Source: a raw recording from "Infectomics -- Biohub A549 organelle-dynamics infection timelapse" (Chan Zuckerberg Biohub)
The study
Live A549 human lung adenocarcinoma cells were filmed in 3D over time on Mantis, a correlative label-free and light-sheet microscope, to follow organelles during infection. With this marker the archive holds 45 dengue fields (MOI 5, five wells) and 9 uninfected control fields (one well). Fields of one well can overlap, so they are not independent replicates.

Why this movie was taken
It is one field of the dengue set (MOI 5), not chosen for what it shows. Left panel: fluorescence, green = SEC61B (endoplasmic reticulum), magenta = pAL40 (viral infection reporter). From general knowledge, not the record, such flavivirus sensors are anchored in the endoplasmic reticulum and move into the nucleus once the viral protease cuts them. Right panel: label-free phase, same field, one plane. 67 frames, 30 min apart, 3 to 36 h after infection (taking the archive's 'hours post perturbation' as the first frame); 0.227 µm per pixel. Fluorescence is a projection that may not span the cells' whole depth, shown at gamma 0.7 with fixed contrast; the brightest parts can saturate. Bleaching, drift and focus are uncorrected.

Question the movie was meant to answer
Do the reporter's location, the endoplasmic reticulum and the cells' shape or number change after dengue virus is added, and if so when and in which cells?

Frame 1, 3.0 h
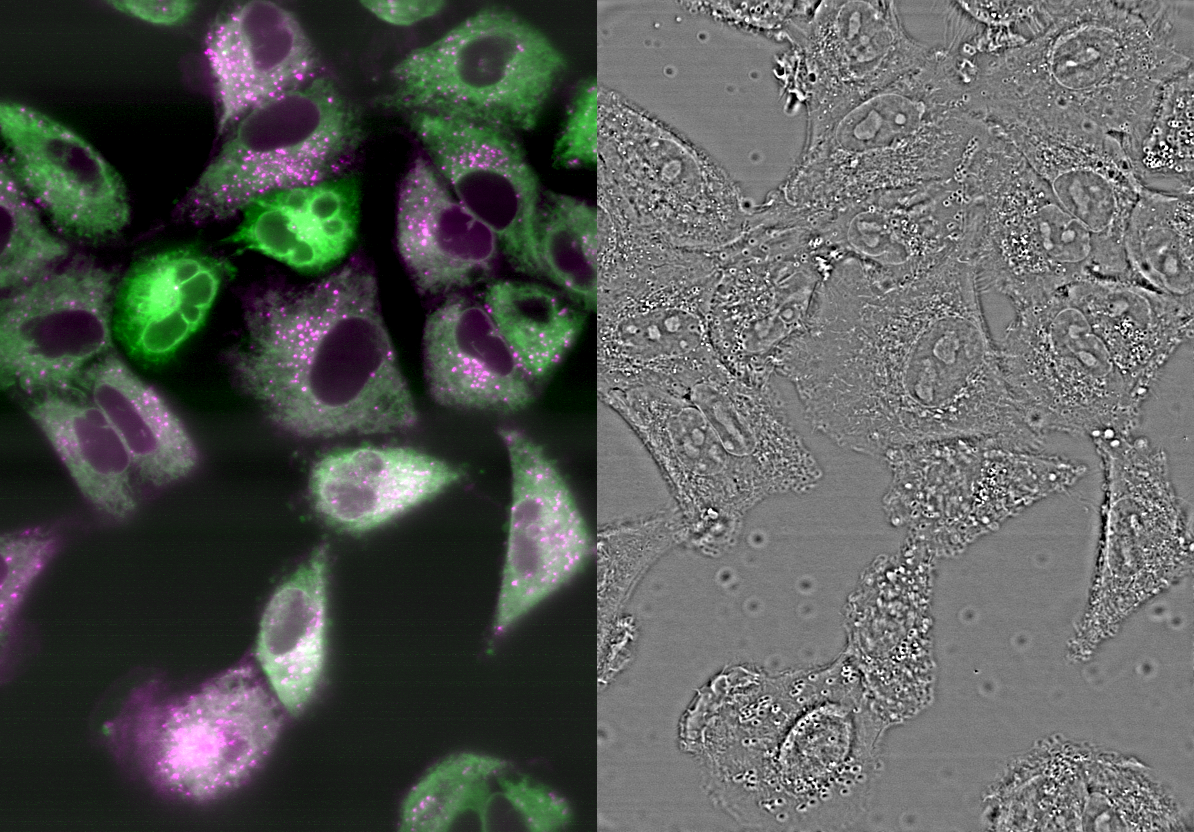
These A549 lung epithelial cells carry SEC61B, a subunit of the protein-translocation channel, which marks the endoplasmic reticulum (ER) as a fine network continuous with the nuclear envelope. Dengue depends on this organelle: its RNA genome is translated there into one polyprotein, which the viral NS2B-NS3 and host proteases cut, and in other work the virus remodels ER membranes into replication compartments. If pAL40 works like similar sensors, viral protease should free it from the ER to enter the nucleus, so nuclear signal would report viral translation rather than mere virus entry.

At 3 h that switch appears off in most cells: nuclei are darker than the reporter-filled cytoplasm, and the faint nuclear signal may be baseline or out-of-focus light. Many cells also hold reporter in bright puncta near the nucleus, possibly lysosomes or aggregates, which cannot be taken as infection. One cell at the lower edge of the group has an intense reporter mass beside or over its nucleus, so its state is ambiguous.

The cells are spread and attached, with clear nucleoli in phase, but already differ. Two make abundant SEC61B with little visible reporter and have several ER-rimmed nuclear lobes or micronuclei, probably pre-existing abnormalities; in them, a missing nuclear signal would say little about infection.

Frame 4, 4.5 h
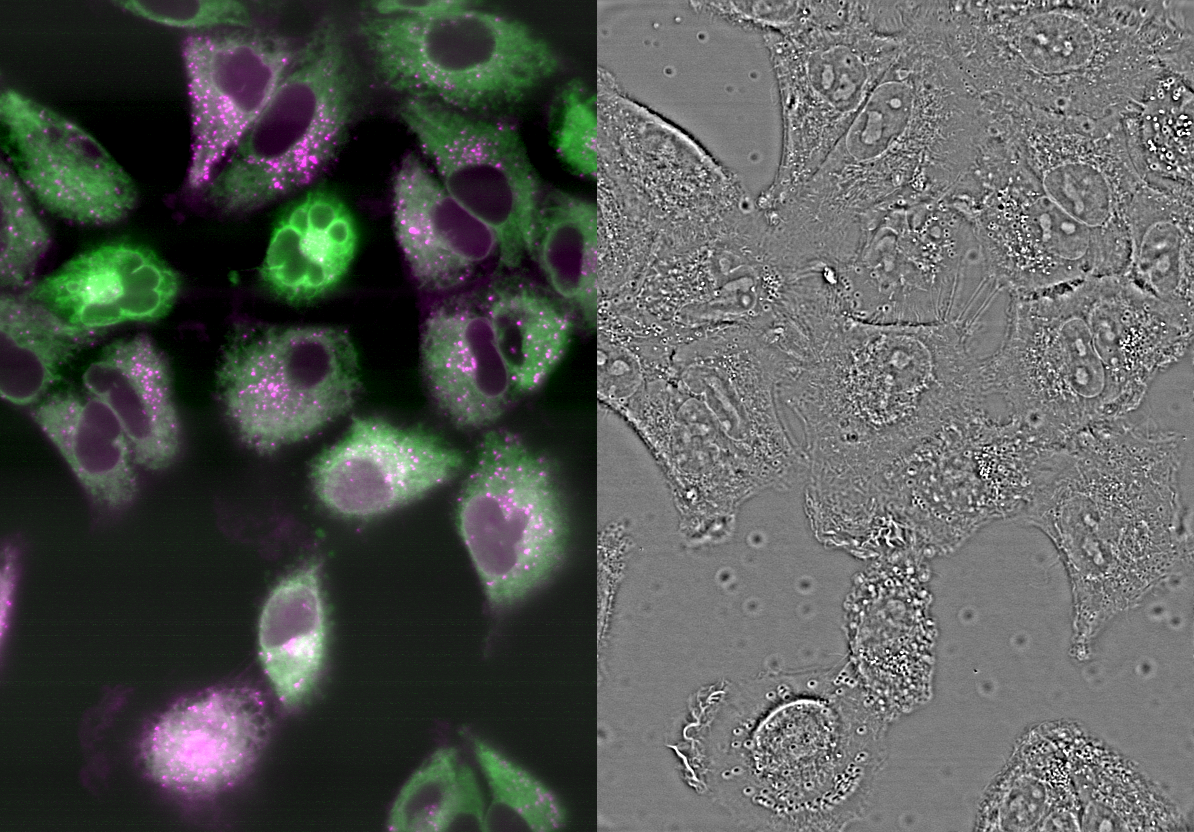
The infection switch still looks off in most cells at 4.5 h. Their nuclei remain darker than the reporter-filled cytoplasm, as expected if little viral protease has accumulated, although these cells may not be infected at all. The lower-right cell and the tapered cell beside it have paler nuclei, but both did at 3 h. The lower-right cell has since spread from a narrow wedge, exposing its nucleus, so this is not clear evidence of cleavage.

The main activity is migration and cytoskeletal remodelling. The two SEC61B-rich, multilobed cells pull apart, drawing out a thin ER-containing strand that carries a small remnant. At 4.5 h the strand still runs from one cell to the remnant, while its other half is too faint to trace, so parting cannot be claimed. They may be sisters from an abnormal division, with the remnant a midbody, but a retraction fibre would look similar.

The large central cell draws in its ER, and its dark nuclear area shrinks. Phase shows a larger nucleus, so overlying ER and puncta probably cover part of it. The reporter-bright lower cell becomes more compact but keeps a flat skirt, so its state remains unresolved.

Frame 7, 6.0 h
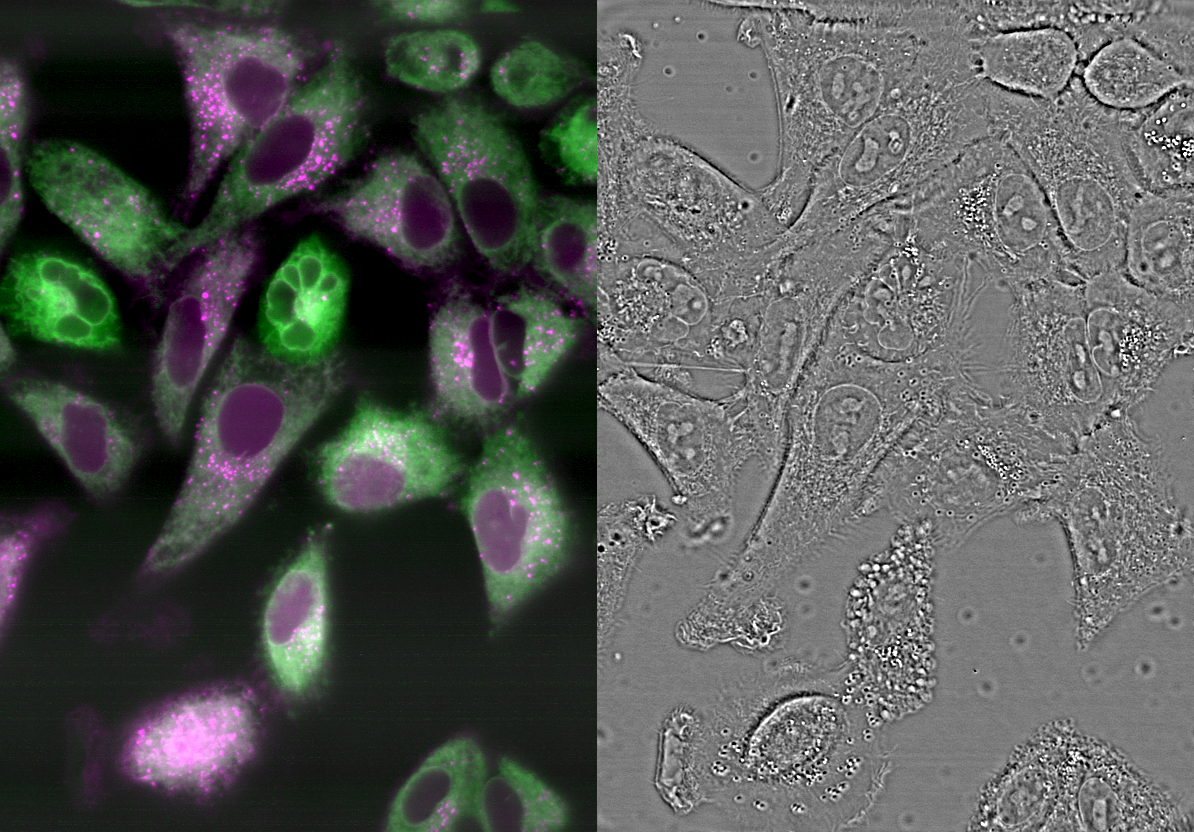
The field is dominated by division and migration, while the infection switch still looks off in most cells. One well-spread upper-right cell had a clear interphase nucleus until 5.0 h, contracted into a thick body without an evident nuclear outline by 5.5 h, and is now two compact cells. That is mitosis, so at least this cell still cycles; its infection status is unknown.

The paired cells on the left separate: one elongates into the space between the SEC61B-rich cells while the other moves away. The large central cell stretches into a polarized migrating shape, exposing its full nucleus, which supports the view that overlying ER had hidden part of it.

The strand between the multilobed cells still spans both of them through its remnant at 5.5 h, but it is not evident at 6.0 h. A midbody-like remnant on a bridge favours a late cytokinetic link, without proving it.

The paler nuclei have not clearly brightened relative to their cytoplasm, so reporter cleavage remains unproven.

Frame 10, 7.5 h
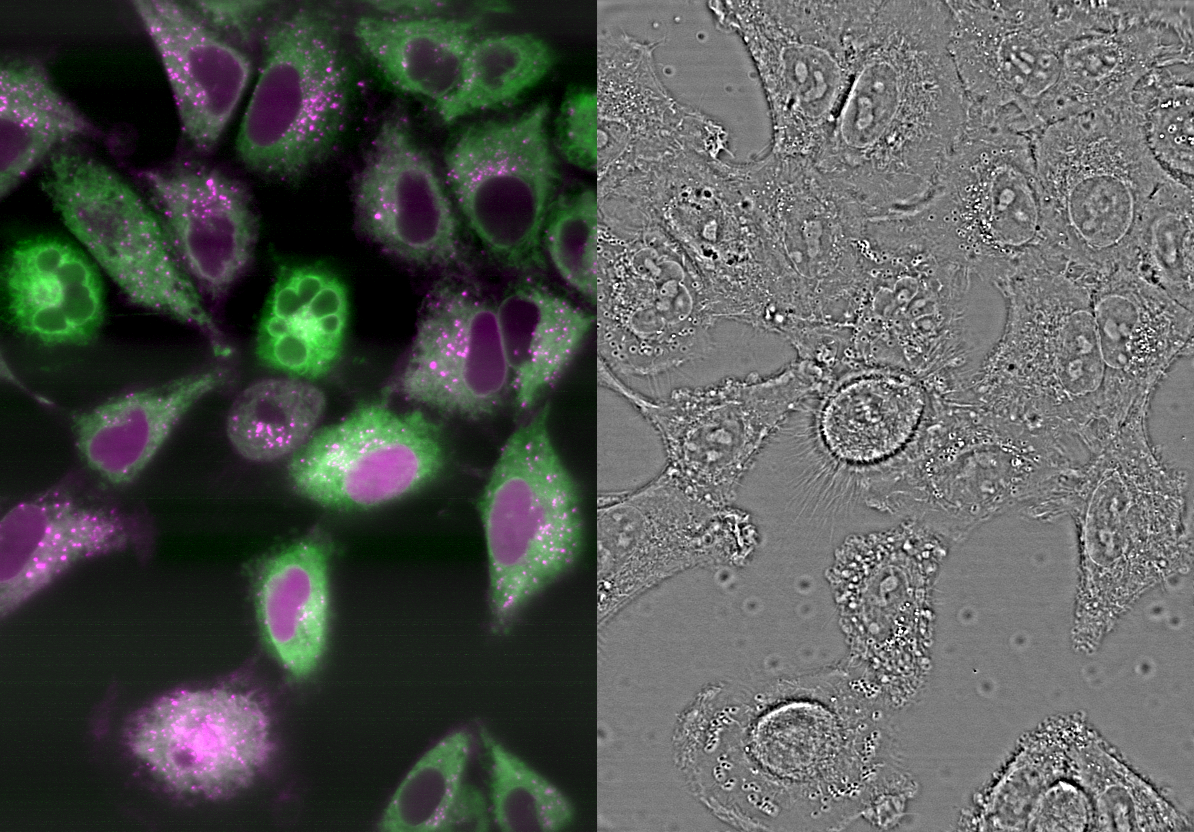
The infection switch now appears to be turning on in a few cells. In the SEC61B-rich cell just right of centre, the nucleus goes from paler than its cytoplasm to strongly reporter-filled, rising mainly between 7.0 and 7.5 h. The tapered cell's nucleus also brightens, and the lower-right cell's more weakly. Most other nuclei stay dark, so a field-wide intensity change is unlikely. This is what viral protease freeing the reporter from the ER would produce, although these nuclei were pale from the start and a focus contribution remains possible. Their ER shows no obvious collapse.

The large central cell enters mitosis: still flat with a clear nucleus at 7.0 h, by 7.5 h it is a ball anchored by retraction fibres. Its reporter-filled nuclear outline is gone, probably through envelope breakdown, and its puncta cluster around an ER-poor centre. The upper-right daughters have rebuilt clear nuclei and flattened, completing their division. The bottom cell's reporter mass overlies its nucleus, so it remains ambiguous.

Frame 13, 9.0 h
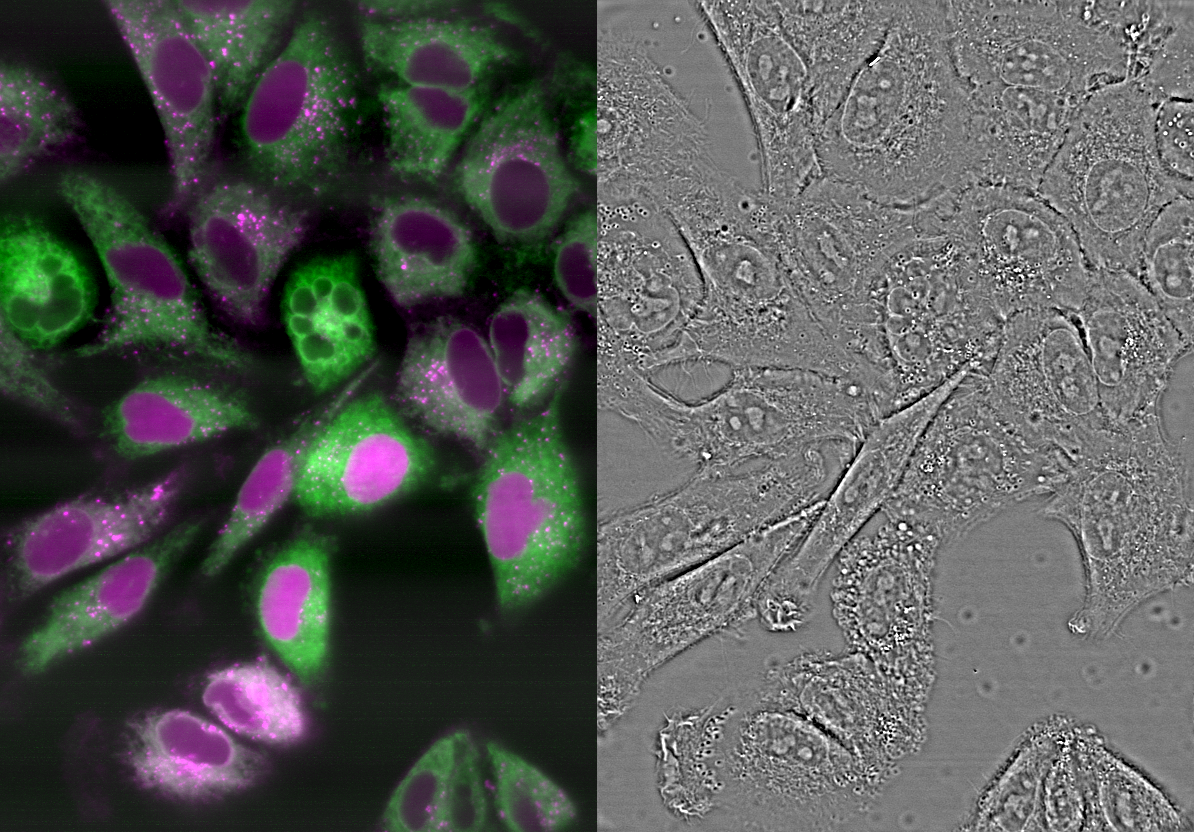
The infection switch strengthens in the same three cells: the SEC61B-rich cell right of centre, its right-hand neighbour and the cell below it. Their nuclei brighten progressively to 9.0 h while reporter in the surrounding ER fades, leaving SEC61B to dominate there. That opposite movement favours relocation by viral protease over focus drift, though it remains indirect evidence. A cell left of centre may be starting the same change. The ER of these cells stays spread around the nucleus.

Two other cells complete division. The central cell has split by 8.0 h, and its daughters elongate apart, rebuilding nuclei of intermediate brightness whose infection state is unclear. The reporter-rich bottom cell is rounded on retraction fibres at 8.0 h, with a dark plate probably marking chromosomes, and is two cells by 8.5 h. Its daughters' re-formed nuclei are darker than their cytoplasm, which resolves the earlier ambiguity: abundant reporter there was mostly cytoplasmic, without evident cleavage.

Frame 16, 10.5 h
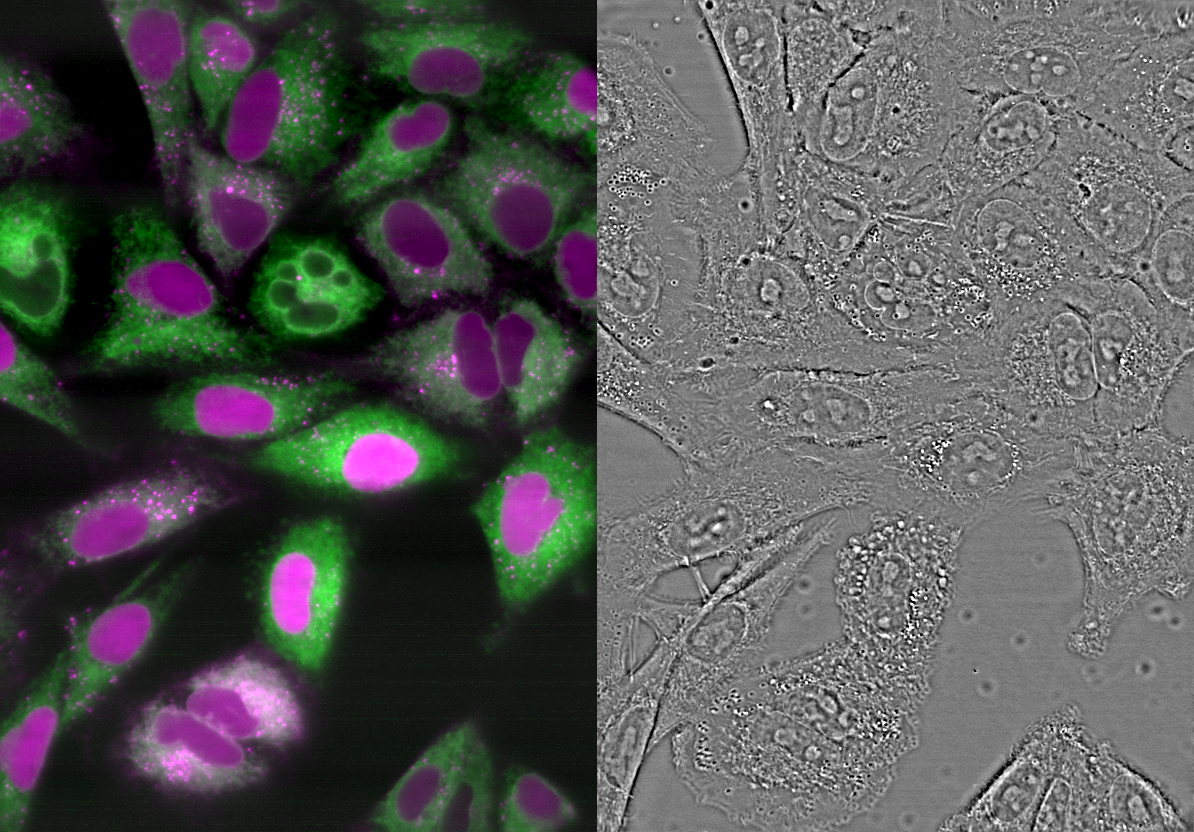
The infection switch spreads while deepening in the first cells. The left-of-centre cell flagged at 9.0 h joins them: its nucleus gains reporter, mainly after 9.5 h, while its cytoplasm becomes mostly SEC61B with scattered puncta, consistent with protease-released reporter leaving the ER. The three leaders remain strongly nuclear, but the brightest nuclei may saturate, so a plateau cannot be judged. Several other nuclei brighten moderately, including those of the two spindle-shaped cells at lower left, probably the central cell's daughters. That could be early cleavage, or flattening and focus.

One of these spindle cells retracts its long upper process by 9.5 h and shortens, with phase-bright blebs at its lower end, then spreads again. Its nucleus dims only briefly, so this looks like migration rather than death.

The upper-right daughters separate. The bottom daughters flatten against each other, nuclei still darker than their reporter-rich cytoplasm. The leaders are still attached, with ER around the nucleus and no visible collapse.

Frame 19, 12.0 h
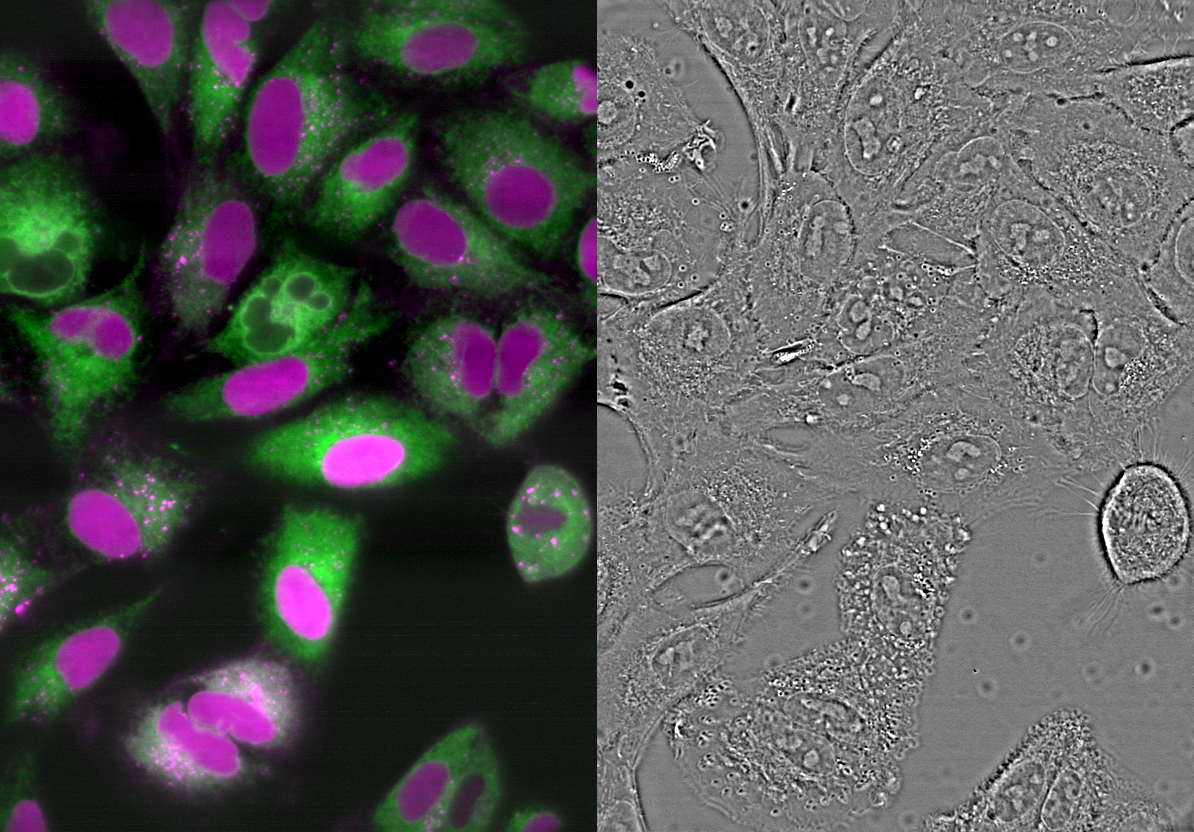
A cell that had already switched on now appears to enter mitosis: the right-hand leader is spread with a strongly reporter-filled nucleus through 11.5 h, then by 12.0 h is a smooth ball on retraction fibres. Its reporter is spread through the cell around a darker centre, probably condensed chromosomes, as expected if the nuclear envelope broke down and released it. This loss of nuclear signal therefore doesn't mean infection reversed. Early death is possible, but no blebbing or fragmentation is visible. If the reporter reads infection correctly, viral protease activity has not yet blocked entry into division.

Elsewhere the switch probably keeps spreading. The bottom daughters' nuclei brighten progressively, no longer clearly darker than their reporter-rich cytoplasm, and the spindle-shaped cells at lower left also gain nuclear signal. Early cleavage fits, although post-mitotic import or flattening could contribute. The triangular left-hand cell's nucleus brightens, then folds into two lobes by 12.0 h. The multilobed cells still show almost no reporter, and the other two leaders keep a spread ER.

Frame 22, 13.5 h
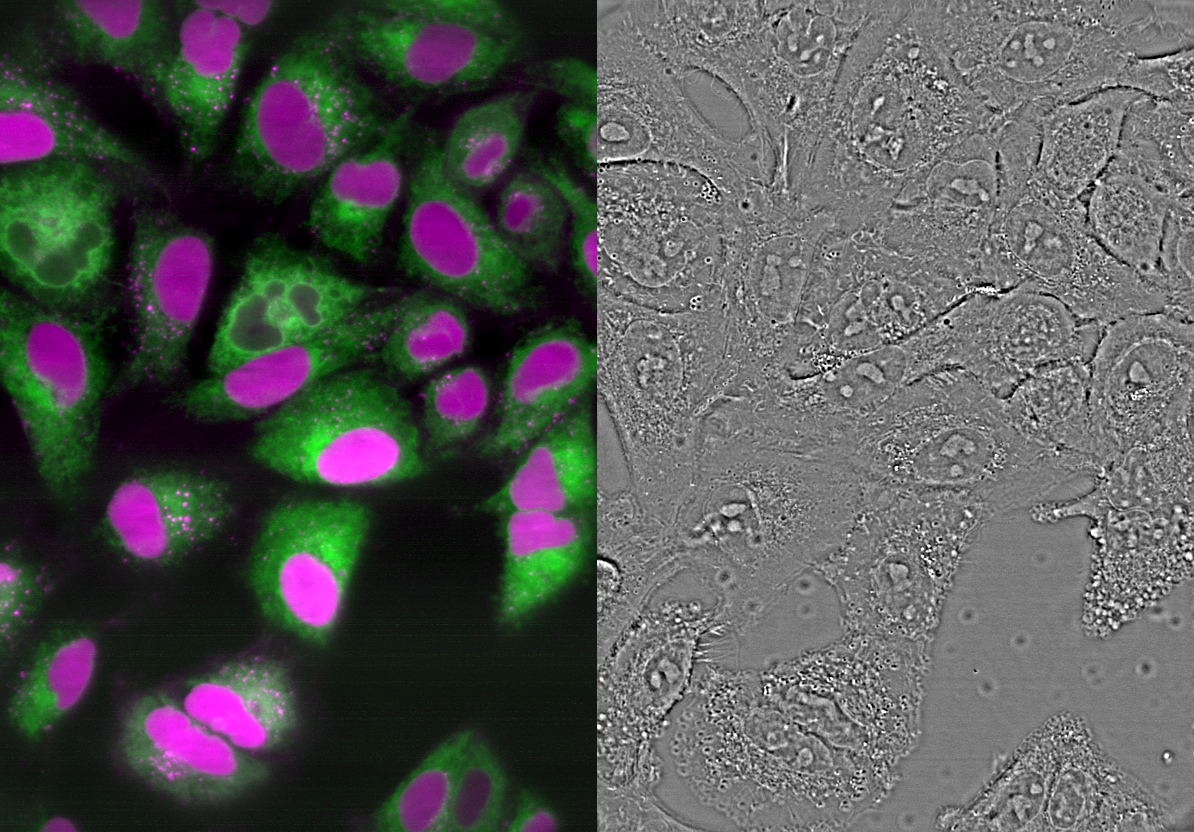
The right-hand leader completes division, confirming that its rounding was mitosis rather than death. Two daughters are present by 12.5 h, with small nuclei already regaining reporter, and by 13.0 h those nuclei are larger and strongly filled. Such fast refilling suggests a soluble, imported reporter pool passed to both daughters, as expected if viral protease had already cut it; in uninfected control fields, newly divided cells rebuild dark nuclei.

Two more cells with reporter-filled nuclei, one at upper right and one from the touching pair below it, round up by 13.0 h around dark chromosome areas. Each is two cells by 13.5 h, with reporter concentrated in small new nuclei. Apparent switching therefore still hasn't blocked division.

The bottom daughters' nuclei brighten while their cytoplasmic reporter fades, strengthening the case for cleavage there. The triangular left-hand cell's nucleus becomes a single oval again, so its lobes were a transient fold.

Nuclear reporter now predominates in nearly all reporter-expressing cells. In the uninfected fields reporter stays with the ER and nuclei stay dark at this time, so the switch goes with infection rather than with imaging or culture time. The ER shows no clear collapse. The central multilobed cell's lobes are just beginning to pale; its left counterpart stays dark.

